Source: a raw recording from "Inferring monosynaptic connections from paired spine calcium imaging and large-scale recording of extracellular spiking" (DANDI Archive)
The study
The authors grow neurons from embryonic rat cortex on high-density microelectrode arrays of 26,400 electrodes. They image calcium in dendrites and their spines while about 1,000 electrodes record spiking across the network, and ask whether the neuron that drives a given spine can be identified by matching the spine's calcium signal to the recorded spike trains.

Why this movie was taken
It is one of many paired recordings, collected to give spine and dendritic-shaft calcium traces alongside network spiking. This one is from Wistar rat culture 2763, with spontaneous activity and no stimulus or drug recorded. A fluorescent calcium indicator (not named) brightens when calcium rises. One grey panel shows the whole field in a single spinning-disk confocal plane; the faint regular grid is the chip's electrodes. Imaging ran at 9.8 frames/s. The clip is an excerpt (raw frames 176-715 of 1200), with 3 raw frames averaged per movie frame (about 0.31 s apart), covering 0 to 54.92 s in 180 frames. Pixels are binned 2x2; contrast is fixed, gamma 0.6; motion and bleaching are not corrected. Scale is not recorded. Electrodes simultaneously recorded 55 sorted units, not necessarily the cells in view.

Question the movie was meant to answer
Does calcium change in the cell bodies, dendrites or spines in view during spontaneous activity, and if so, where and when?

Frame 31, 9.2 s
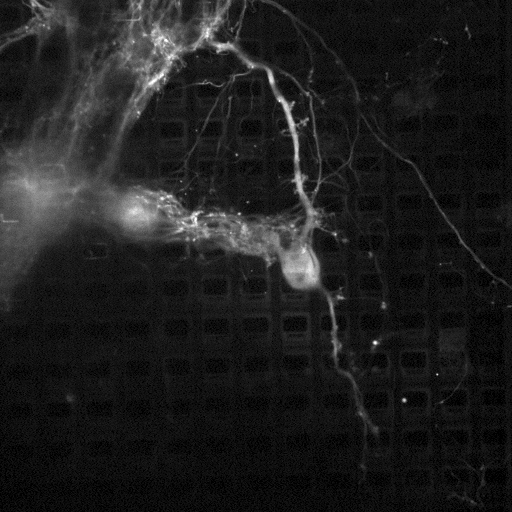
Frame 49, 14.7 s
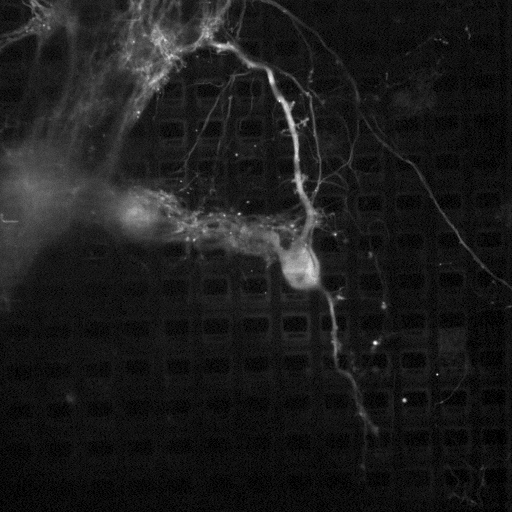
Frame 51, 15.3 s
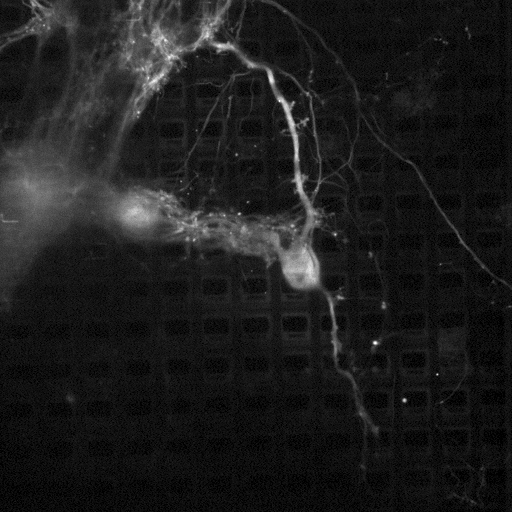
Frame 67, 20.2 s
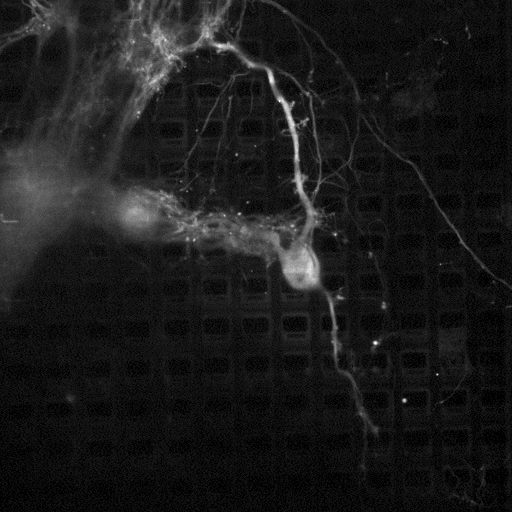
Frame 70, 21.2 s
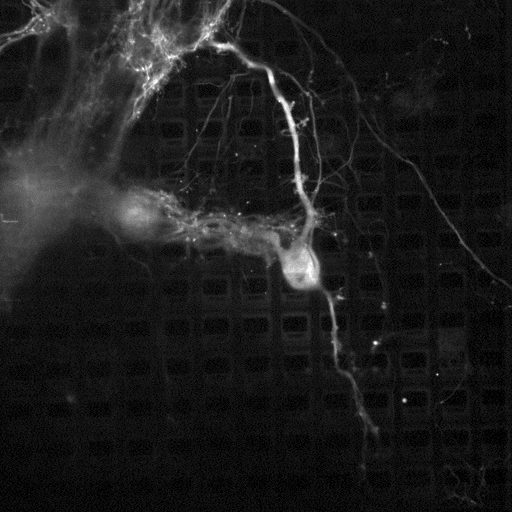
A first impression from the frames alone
One small contact lights repeatedly with the bundle subgroup while the shaft beside it stays almost level. Frames: the protrusion brightens at 9.2, 32.2, 35.3 and 53.4 s, each time with the bundle's fine fibres, while the adjacent shaft and the soma change little. A protrusion there also brightens against a falling shaft near 38.5 s. Knowledge: NMDA-receptor calcium can stay inside a spine, and boutons also show spike-driven calcium. Inference: this is either a repeatedly driven spine or an active bouton on the process. It is the best candidate here for the study's spine-to-unit matching, because the target cell is not masking it with its own spikes. It also asks why input that recurs reliably leaves the cell almost silent.

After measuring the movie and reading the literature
A bump lights while its branch stays dim
A tiny bump on a rat neuron's thin branch brightened at all seven bursts tested of nearby fibres in one recording, in five of them with the branch almost level, but only weakly at three of eight in a second recording, so it may be an input site or a fibre lying across the branch.

A neuron in this culture sends a thin knobbly process from the pole of its soma opposite the main dendrite. The first reader saw a protrusion on it brighten with a neighbouring fibre bundle while the process stayed nearly level. That is in the pixels. In the main movie the knob exceeded threshold at 7 of 7 bundle events, and the shaft was quiet in five of these. At 9.2, 32.2 and 35.3 s it rose 24-39 units while the shaft moved 6 or less; at 53.4 s the shaft rose too. Control points on the shaft edge crossed threshold at 1 of 15 events each, and quiet windows gave 0 of 78 false positives. The time lock to the bundle (r=0.75) exceeds every circular shift. Scattered light is unlikely: the spots are a few pixels wide, and their size does not follow the bundle's.

A second recording of the same field shows the same map, but the knob passes threshold at only 3 of 8 events, and none of its four shaft-quiet events does so. The finding is one site in one cell, strong in one recording and weak in the next.

What the knob is was not tested. A spine receiving burst-locked input is slightly favoured (about 45%). It is a visible protrusion, and in the main movie it keeps 0.76 of its rise one frame later, against 0.38 for the bundle and 0.04-0.38 for six beads off the cell. A crossing fibre is nearly as likely (about 42%), because the signal runs obliquely to the far edge of the shaft.

I had concluded that the streak contains two independent sources. Checked movie by movie, that does not hold: the knob and the far point rise together in the main movie (r=0.79, p=0.035), and the apparent independence came from pooling with the second, where motion contributes. Only their different decay in the main movie (difference 0.32, interval 0.19-0.48) still suggests more than one source. The second locus also fires apart from the bundle at 48.8 s.

One optical plane means overlap in depth could create the whole effect; averaging three frames leaves decay resting on a point or two. A z-stack, labels, blockers and per-unit spikes are needed.

Spine signals independent of the cell's spikes, and crossing boutons that imitate them, are both described in PMC6821494. The source paper could not be opened, but its record shows spine-versus-shaft traces are its planned measurement. What remains is one more example, and a caution against drawing a single region over this streak.

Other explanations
1. Crossing bundle axon or dendrite over the process, one or several. About 42%. FOR: oblique course to the far edge; bundle-locked beads off the cell; knob and far point co-vary in the main movie, as one fibre would. AGAINST: knob decay slower than any of six beads; no parent fibre could be traced, although that test was spoilt by motion.

2. Shaft signal plus scattered bundle light (the stated refuter). About 3%. AGAINST: spots about 3 px wide, flat background, control points 1 of 15, amplitude unrelated to bundle amplitude.

3. Motion or alignment. About 3% for the knob; larger for the far point, whose amplitude correlates with x-motion in the second recording (r=-0.60 at the first placement). Seed maps show motion dipoles. The knob survives local gradient regression with 0 of 78 false positives.

4. Local dendritic spike. About 4%. AGAINST: the signal spans a few pixels, not a length of shaft.

5. The process is itself an axon and the knob its bouton. About 3%; untested.

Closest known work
Nearest: PMC6821494 (opened). Same: spine calcium independent of the cell's own spikes after removing that component; it also warns that crossing axons and boutons "would otherwise appear as strongly independent dendrite or spine activity" and excludes bead-like ones. Differs: in vivo mouse cortex, two-photon, 3D masks. Left as new here: only one further example, in rat culture on an electrode chip.

PMC11239177 (opened): spontaneous local calcium at spine and shaft synapses, 59-61% inside input barrages; in vivo voltage clamp.

PMC6664352 (opened; review): synaptic calcium mostly confined to the spine; bouton signals vary more than 10-fold along one axon.

PMC6477507 (opened): spike-evoked calcium in boutons of cultured neurons, highly variable between boutons; targeted indicator.

PMC9371948 (opened): NMDA-receptor spine transients in culture in TTX and zero magnesium; not network-driven.

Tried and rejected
- My earlier claim that the streak is two independent sources is withdrawn. It rested on pooling two recordings (r=-0.16); in the main movie knob and far point rise together (r=0.79, p=0.035), and the negative value comes from the second (-0.54, p=0.17), where x-motion contributes.
- Knob-strip coupling (pooled r=0.67) is not significant within either movie (0.56, p=0.19; 0.59, p=0.15).
- Scattered light: rejected.
- Subtracting a shaft factor fitted on large events: unreliable, residuals down to -59 at the knob.
- Tracing the parent fibre: failed through motion dipoles.
- Spike matching per unit: impossible, no per-unit spike times here.
- 'Reliable input, silent cell': the knob exceeds threshold at 3 of 8 events in the second recording, the soma rises at three main-movie events, and one contact need not fire a cell (established knowledge).

PROCESSING. Projection: one plane, so overlap in depth could produce the whole effect at the shaft. Averaging of 3 raw frames (0.31 s) blurs onset order and leaves decay resting on one or two points. Pixels are 2x2 binned. The excerpt covers 540 of 1200 raw frames, so reliability is for this window only. Display clipping is confined to few pixels in most sampled frames, 1,015 at 3.1 s; none of the tested small events relies on those.

